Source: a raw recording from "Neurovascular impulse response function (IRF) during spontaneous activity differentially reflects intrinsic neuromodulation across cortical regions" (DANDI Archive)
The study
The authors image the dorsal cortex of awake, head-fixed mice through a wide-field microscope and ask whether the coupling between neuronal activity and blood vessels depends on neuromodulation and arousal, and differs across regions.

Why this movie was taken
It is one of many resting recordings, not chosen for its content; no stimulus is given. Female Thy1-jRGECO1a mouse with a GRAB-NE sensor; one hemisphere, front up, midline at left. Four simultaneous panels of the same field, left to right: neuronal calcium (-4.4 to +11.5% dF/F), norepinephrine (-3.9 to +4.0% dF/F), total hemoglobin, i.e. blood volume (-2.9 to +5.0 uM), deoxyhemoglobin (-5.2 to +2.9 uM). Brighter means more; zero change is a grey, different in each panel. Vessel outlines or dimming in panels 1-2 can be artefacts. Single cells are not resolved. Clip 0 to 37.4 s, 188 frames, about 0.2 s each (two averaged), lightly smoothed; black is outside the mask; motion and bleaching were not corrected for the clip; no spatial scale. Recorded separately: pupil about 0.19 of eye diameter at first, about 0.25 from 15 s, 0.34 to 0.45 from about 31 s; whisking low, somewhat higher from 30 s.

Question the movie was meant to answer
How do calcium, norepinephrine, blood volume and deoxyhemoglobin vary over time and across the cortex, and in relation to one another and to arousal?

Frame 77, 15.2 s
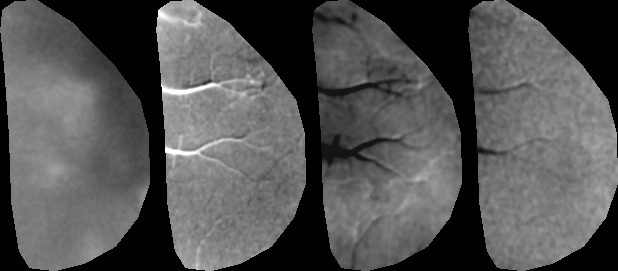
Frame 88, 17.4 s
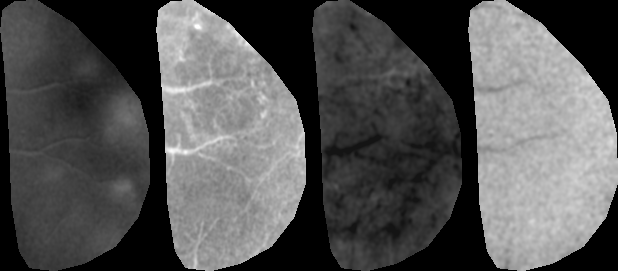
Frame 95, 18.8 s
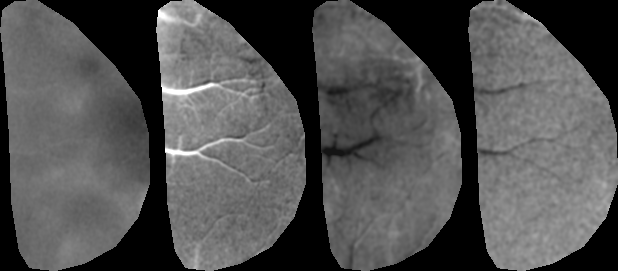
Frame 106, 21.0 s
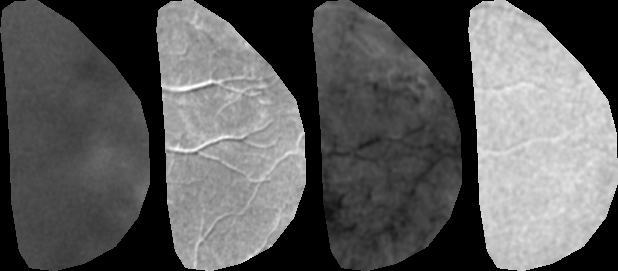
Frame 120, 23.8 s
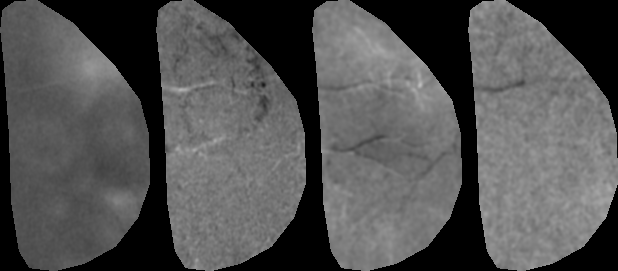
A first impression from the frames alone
Abrupt full-width loss of venous total hemoglobin at the start of broad calcium bursts and arousal steps. Seen: at 15.2, 18.8 and 31.6 to 32.0 s the vein trunks become very dark in total hemoglobin and bright in the norepinephrine panel, across their width, as widespread calcium rises begin; the 15.2 s event coincides with the first pupil step. Nearby tissue does not lose blood to the same degree. Inference: veins may be briefly compressed or emptied, for example by a pressure or body-movement event that accompanies a small arousal, rather than responding passively to arterial inflow. Axial movement and spectral-separation error in large vessels are serious alternatives.

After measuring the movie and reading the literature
Brain surface veins briefly lose blood at arousal
In two of three resting mice, the largest apparent loss of blood from the big surface veins near the brain's midline came as cortical activity suddenly rose; squeezing by pressure inside the head could cause this but was not measured, and brain movement is not excluded.

What could not be tested comes first: vein diameter, pressure, raw wavelengths, three-dimensional motion and body movement were not available, so the cause is inferred.

In a resting mouse, cortical calcium rises broadly at 15.2, 18.8 and 31.6 s. At 15.2 s the large veins near the midline lose total hemoglobin in two 0.2 s frames (-0.89 to -2.64 uM) while adjacent tissue changes by -0.3. The darkening is symmetric across the vein and survives motion regression. The events at 18.8 and 31.6 s are weaker: tissue falls half as much as the veins, and the vein-specific part disappears after motion regression, although a drop at 32.2 s survives. So one of three named events is clear. The brightening in the norepinephrine panel is best read as less blood over the sensor, or movement.

In this movie 5 of 7 broad calcium rises carry a vein drop among the strongest 20% of moments (p=0.011; 4 of 7, p=0.034, after motion regression); in the same mouse's other movie 2 of 5 (p=0.017; 3 of 5, p=0.073). In the four movies of other mice it is 2 of 9, which is chance. Seen the other way, the largest vein drop in each movie lies near a broad calcium rise in 5 of 6 movies, including 3 of 4 from other mice; this test was chosen after seeing the data and one hit shows edge movement. Two cases in a second mouse, 014 and 006, look alike by eye and precede arterial brightening. A third mouse shows none. Hence: large vein drops tend to occur at calcium rises, but most rises outside this mouse have no clear drop.

Against the reading, in the first frame total but not deoxyhemoglobin falls in the veins, and some dips come without a calcium rise. The two-wavelength conversion could turn a focus change into an apparent loss. Calcium light leaking into reflectance is unlikely, because local calcium leaves almost no same-frame imprint. I put real venous loss at 55% and motion at 30%.

The phenomenon is in print: PMC11931294 reports an early hemoglobin decrease in the large draining veins at locomotion onset, before the arterial rise, with intracranial pressure suggested. It had no neural or pupil data. What may be new is the timing against calcium at nominal rest; since locomotion was not available, walking-free occurrence is not shown. The dataset abstract does not mention it; the full paper was not found.

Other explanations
1) Brain motion or focus shift at arousal (about 30%). For: derivative edges at fr77-79; 18.8 and 31.6 s vanish after regression; motion terms explain 12-37% of the vein signal across movies; HbR mismatch at fr76. Against: symmetric part dominates at 15.2 s; arteries and veins go opposite ways; five events survive regression. The motion terms come from the NE panel, itself partly hemodynamic, so the regression is imperfect either way. 
2) Veins lagging ordinary blood-volume swings (about 10%). For: dips at 30.2-30.8 s before the large calcium rise; tissue also dips at 18.8 and 31.6 s; dips without calcium rise in 006 (14.8, 22.8 s). Against: speed at 15.2 s. 
3) jRGECO light leaking into 525 nm reflectance (about 5%). For: same-frame onset; HbR is anticorrelated with global calcium at zero lag (-0.54). Against: local calcium has almost no same-frame HbT imprint (r -0.12, slope -0.05 uM per %) and HbT rises about 1 s later; calcium of 6-8% at 35-37 s coexists with high vein HbT. 
The bright NE over veins is most simply a hemodynamic or motion artefact, not norepinephrine release (inference).

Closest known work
Nearest: PMC11931294 (opened: abstract, Introduction, Discussion and Methods passages). Awake mice, optical spectroscopy, 2343 locomotion events: fast HbT decrease in large draining veins of the sagittal sinus (mean minimum -2.8%) before the arterial increase, vein narrowing in an example, intracranial pressure proposed but unmeasured, startle artefact discussed. Same: vessel type, sign, order. Differs: locomotion trigger, 9-12 month mice, no neural or pupil data. Left as new: the timing against cortical calcium during nominal rest; locomotion was not available here, so "without walking" is not shown. It cites Gao and Drew (pressure rises just before locomotion) and Zhang et al. (sharp vein constrictions in awake mice); neither opened. 
PMC4181491 (opened, abstract): dural vessels constrict, pial veins dilate slowly with locomotion; no early pial vein dip, so it does not support this. 
PMC7758068 (opened, searched for vein terms): no such event in those passages. 
PMC11209646 (search result only): arousal, voltage and hemodynamics.

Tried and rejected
Rejected: crosstalk as main cause (local zero-lag test); lateral motion as sole cause at 15.2 s. Not rejected: motion at 18.8 and 31.6 s. Onset locking in other mice: not supported. The 8-onset test gave vein-minus-ring HbT -0.39 (p=0.007) here and -0.36 (p=0.017) in 036, nothing in the others. The 014 and 006 events were found by viewing frames and are post hoc. 
Processing: clips are excerpts chosen partly for pupil variation, two frames (three in 036) are averaged, HbT is smoothed by 1.5 px and clipped. Averaging limits timing to 0.2-0.3 s; smoothing broadens veins, so vein width is not measured; clipping hides the depth. These steps alone would not create a vein-selective drop, but the authors' two-wavelength projection to HbT could turn a focus or position change into one.

